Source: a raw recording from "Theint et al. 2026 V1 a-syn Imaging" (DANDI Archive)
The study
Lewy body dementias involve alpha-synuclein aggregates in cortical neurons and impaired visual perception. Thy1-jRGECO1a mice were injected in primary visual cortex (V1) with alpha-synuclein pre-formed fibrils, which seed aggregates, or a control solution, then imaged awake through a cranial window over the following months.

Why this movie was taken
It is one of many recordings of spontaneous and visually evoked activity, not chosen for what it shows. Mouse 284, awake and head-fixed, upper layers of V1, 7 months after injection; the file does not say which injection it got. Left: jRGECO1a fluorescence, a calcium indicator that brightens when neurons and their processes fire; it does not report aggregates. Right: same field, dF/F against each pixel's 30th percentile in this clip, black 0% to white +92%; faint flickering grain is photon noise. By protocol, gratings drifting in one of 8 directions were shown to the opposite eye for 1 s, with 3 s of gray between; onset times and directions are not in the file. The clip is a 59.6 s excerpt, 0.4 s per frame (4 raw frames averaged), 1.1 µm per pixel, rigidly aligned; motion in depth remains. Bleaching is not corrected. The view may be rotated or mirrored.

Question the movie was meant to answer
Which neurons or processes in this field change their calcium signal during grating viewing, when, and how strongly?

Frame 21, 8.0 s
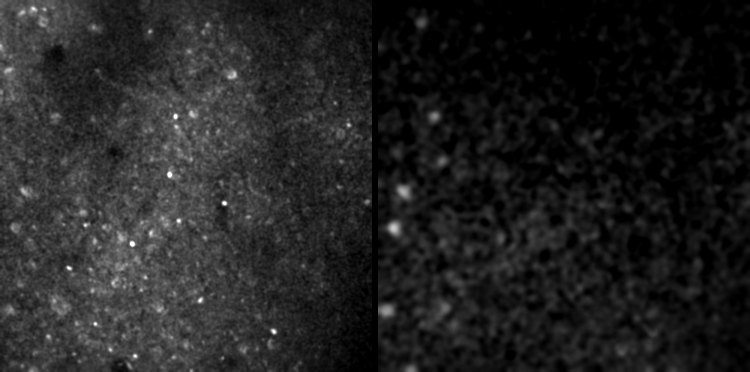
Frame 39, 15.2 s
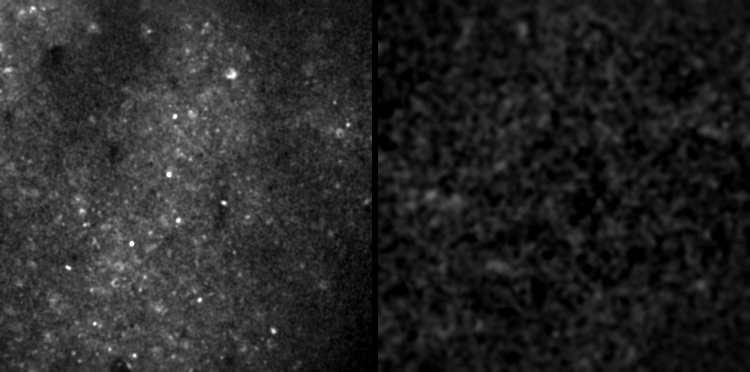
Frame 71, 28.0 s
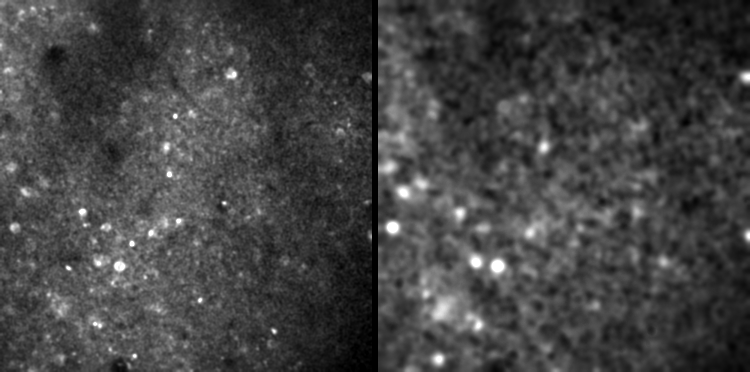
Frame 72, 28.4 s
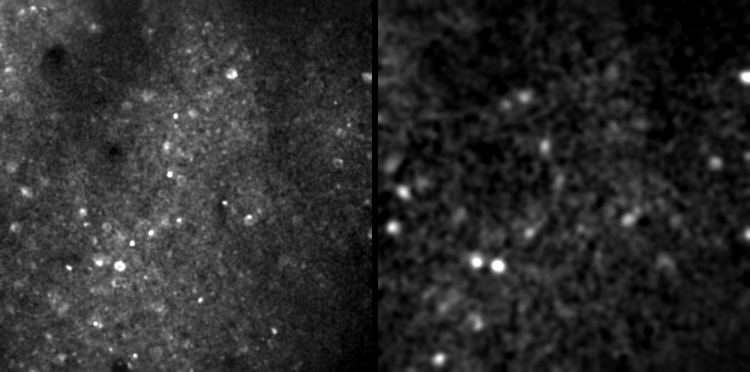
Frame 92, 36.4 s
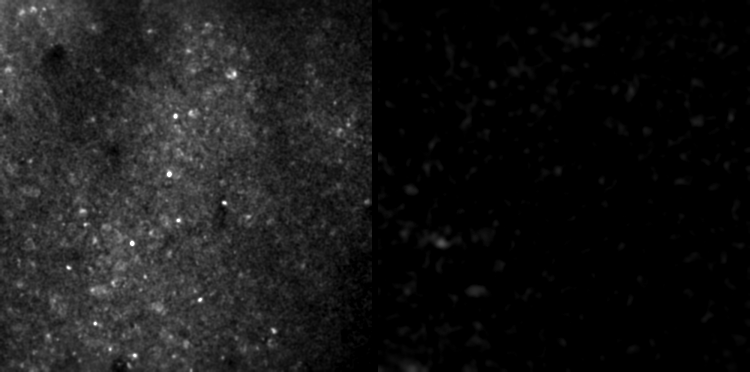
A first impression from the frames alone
Two separated, punctum-like sources switch on and off together, mostly off the grating rhythm. In raw fluorescence both look much like the steady puncta, but they come and go. Both are raised in dF/F, strongly or faintly, at 18.4, 20.4, 22.0, 27.2, 28.0, 30.4, 34.0, 50.8 and 57.6 s. At 30.4 s they are among the very few sources left over near-silent neuropil. The pairing is imperfect: the nearer appears without an obvious partner at 48.4, 49.2 and 54.4 s, and the farther is the clearer one at 39.2 and 56.0 s. They could be two cells sharing input, a state-linked assembly, or two stretches of one process crossing the plane. The notes treat the bright puncta as fixed and do not follow this pair. The pairing comes from sampled frames, so the correlation is not measured.

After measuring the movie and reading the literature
Two flickering spots often brighten together, not always
Two small bright spots about 80 micrometres apart in a mouse's visual cortex usually brighten together, but each sometimes brightens while the other stays dark, so in this one-minute clip they are probably two separate, partly co-active neurons or dendrites, which is ordinary.

The decisive tests cannot be run: there is no z-stack to look for a connecting process, no running or pupil log, and no raw-rate trace. What follows concerns one pair in one minute of one mouse.

Two compact sources about 80 µm apart come and go as described. Both nearly double in brightness, are raised together at eight of nine named times, and neighbouring puncta stay steady.

Their co-activity is real but moderate. With local neuropil, field mean and trend removed, r is 0.52; the dF/F panel and other annuli agree, and discs beside the farther source show nothing. Counting events above five noise units, the farther source joined 12 of 18 of the nearer's, and the nearer joined 15 of 17 of the farther's; 4 and 2 were cleanly exclusive, only one each above eight.

Much speaks against a special bond. Inside each of three epochs r is only 0.32-0.39, with shift tests of 2 in 38, 5 in 39 and 2 in 52, because both are raised together between 18 and 36 s. The pair ranks third of 742 but was picked by eye, and the field-wide p is 0.07; removing fluctuations shared with stable structures lowers r to 0.34-0.46 and the rank to 7-26. The farther source has another partner at 0.52, and pairs this strong occur in three of five other movies.

The rhythm claim needs correcting. The nearer source carries a 0.25 Hz component about nine times its neighbours (p=0.0005), in both halves of the clip; the farther locks in the first seven cycles only, and the difference between them is not established. The field mean peaks at 0.25 Hz in all five grating movies and not in the spontaneous one, which validates the measure.

One process crossing the plane twice is less likely, not excluded. At 49.2 and 54.4 s the nearer is on with the farther near baseline, and at 56.0 s the reverse, with no change in local image match in such frames. Corrected r is 0.57, below the 0.74-0.92 reported within single layer 5 cells by another method, and no linking structure appears. Depth motion may contribute: both follow sharpness and a structural component.

I infer two elements of different cells with partly shared drive of unknown cause. Partly co-active V1 cells are known. The source paper could not be opened, the injection is unknown, and nothing here bears on synuclein.

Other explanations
1) One process or two compartments of one cell: about 0.12. For: zero lag, most events joint, exclusive events few. Against: no linking structure in the maps, clear exclusive events both ways, corrected r 0.57 where V1 layer 5 compartments give 0.74-0.92 (different indicator, rate and method). The deciding test, a z-stack, cannot be run.
2) Depth motion as main cause: about 0.08. For: A and B correlate with sharpness (0.39, 0.51) and with a first structural component (0.55, 0.61); their correlation patterns over 442 stable structures match (0.73); some steady puncta dim as they rise, to -0.41. Against: 60-121 unit rises in one frame, neighbouring puncta steady, local image match unchanged in exclusive frames (0.882, 0.883; joint 0.874; all 0.884, sd 0.014). Likely a minor contributor.
3) Residual neuropil: about 0.03. Against: annulus choice does not matter, control discs near zero.
4) Unusually tight pair-specific assembly: about 0.09. Against: field-wide p 0.07, and 0.21-0.89 after stable components.

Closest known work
Nearest: PMC8376248 (opened, passages): coactive layer 2/3 groups in awake mouse V1, spontaneous and evoked, tested pair by pair with circular shifts. Same: partly co-active cells, similar null. Differs: spike-inferred, followed over weeks, no synuclein. Left as new: only this example, in a jRGECO1a mouse of unknown injection.
PMC5519560 (opened, passages): cell and neuropil noise correlations over at least 200 µm of V1 during gratings. Differs: population averages, other indicators.
PMC6974354 (opened, passages): compartments of one V1 layer 5 cell correlate at 0.74-0.92, branch-specific events under 3%. Used for rival 1. Differs: sparse label, faster imaging.
PMC6181368 (opened, passages): jRGECO1a accumulates in lysosomes of Thy1 lines; may explain steady puncta, not these two.

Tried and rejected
In-plane shift as cause: sd 0.2 px, regression leaves r at 0.52. Steady puncta as controls: mixed signs, clipped, weak. First-difference noise underestimated signal-to-noise; quiet discs used instead. My earlier contrast 'A locked, B not' was dropped: B locks in cycles 1-7 and the difference interval includes zero. Field matching failed.
PROCESSING: clipping touches A in 51 and B in 43 frames, but dF/F gives the same r. Averaging to 0.4 s hides lags under one frame and can merge nearby events into joint ones. A single plane can cut one cell into two spots. The 59.6 s excerpt contains one shared raised epoch that inflates whole-clip r. None of these creates the raw exclusive brightening.

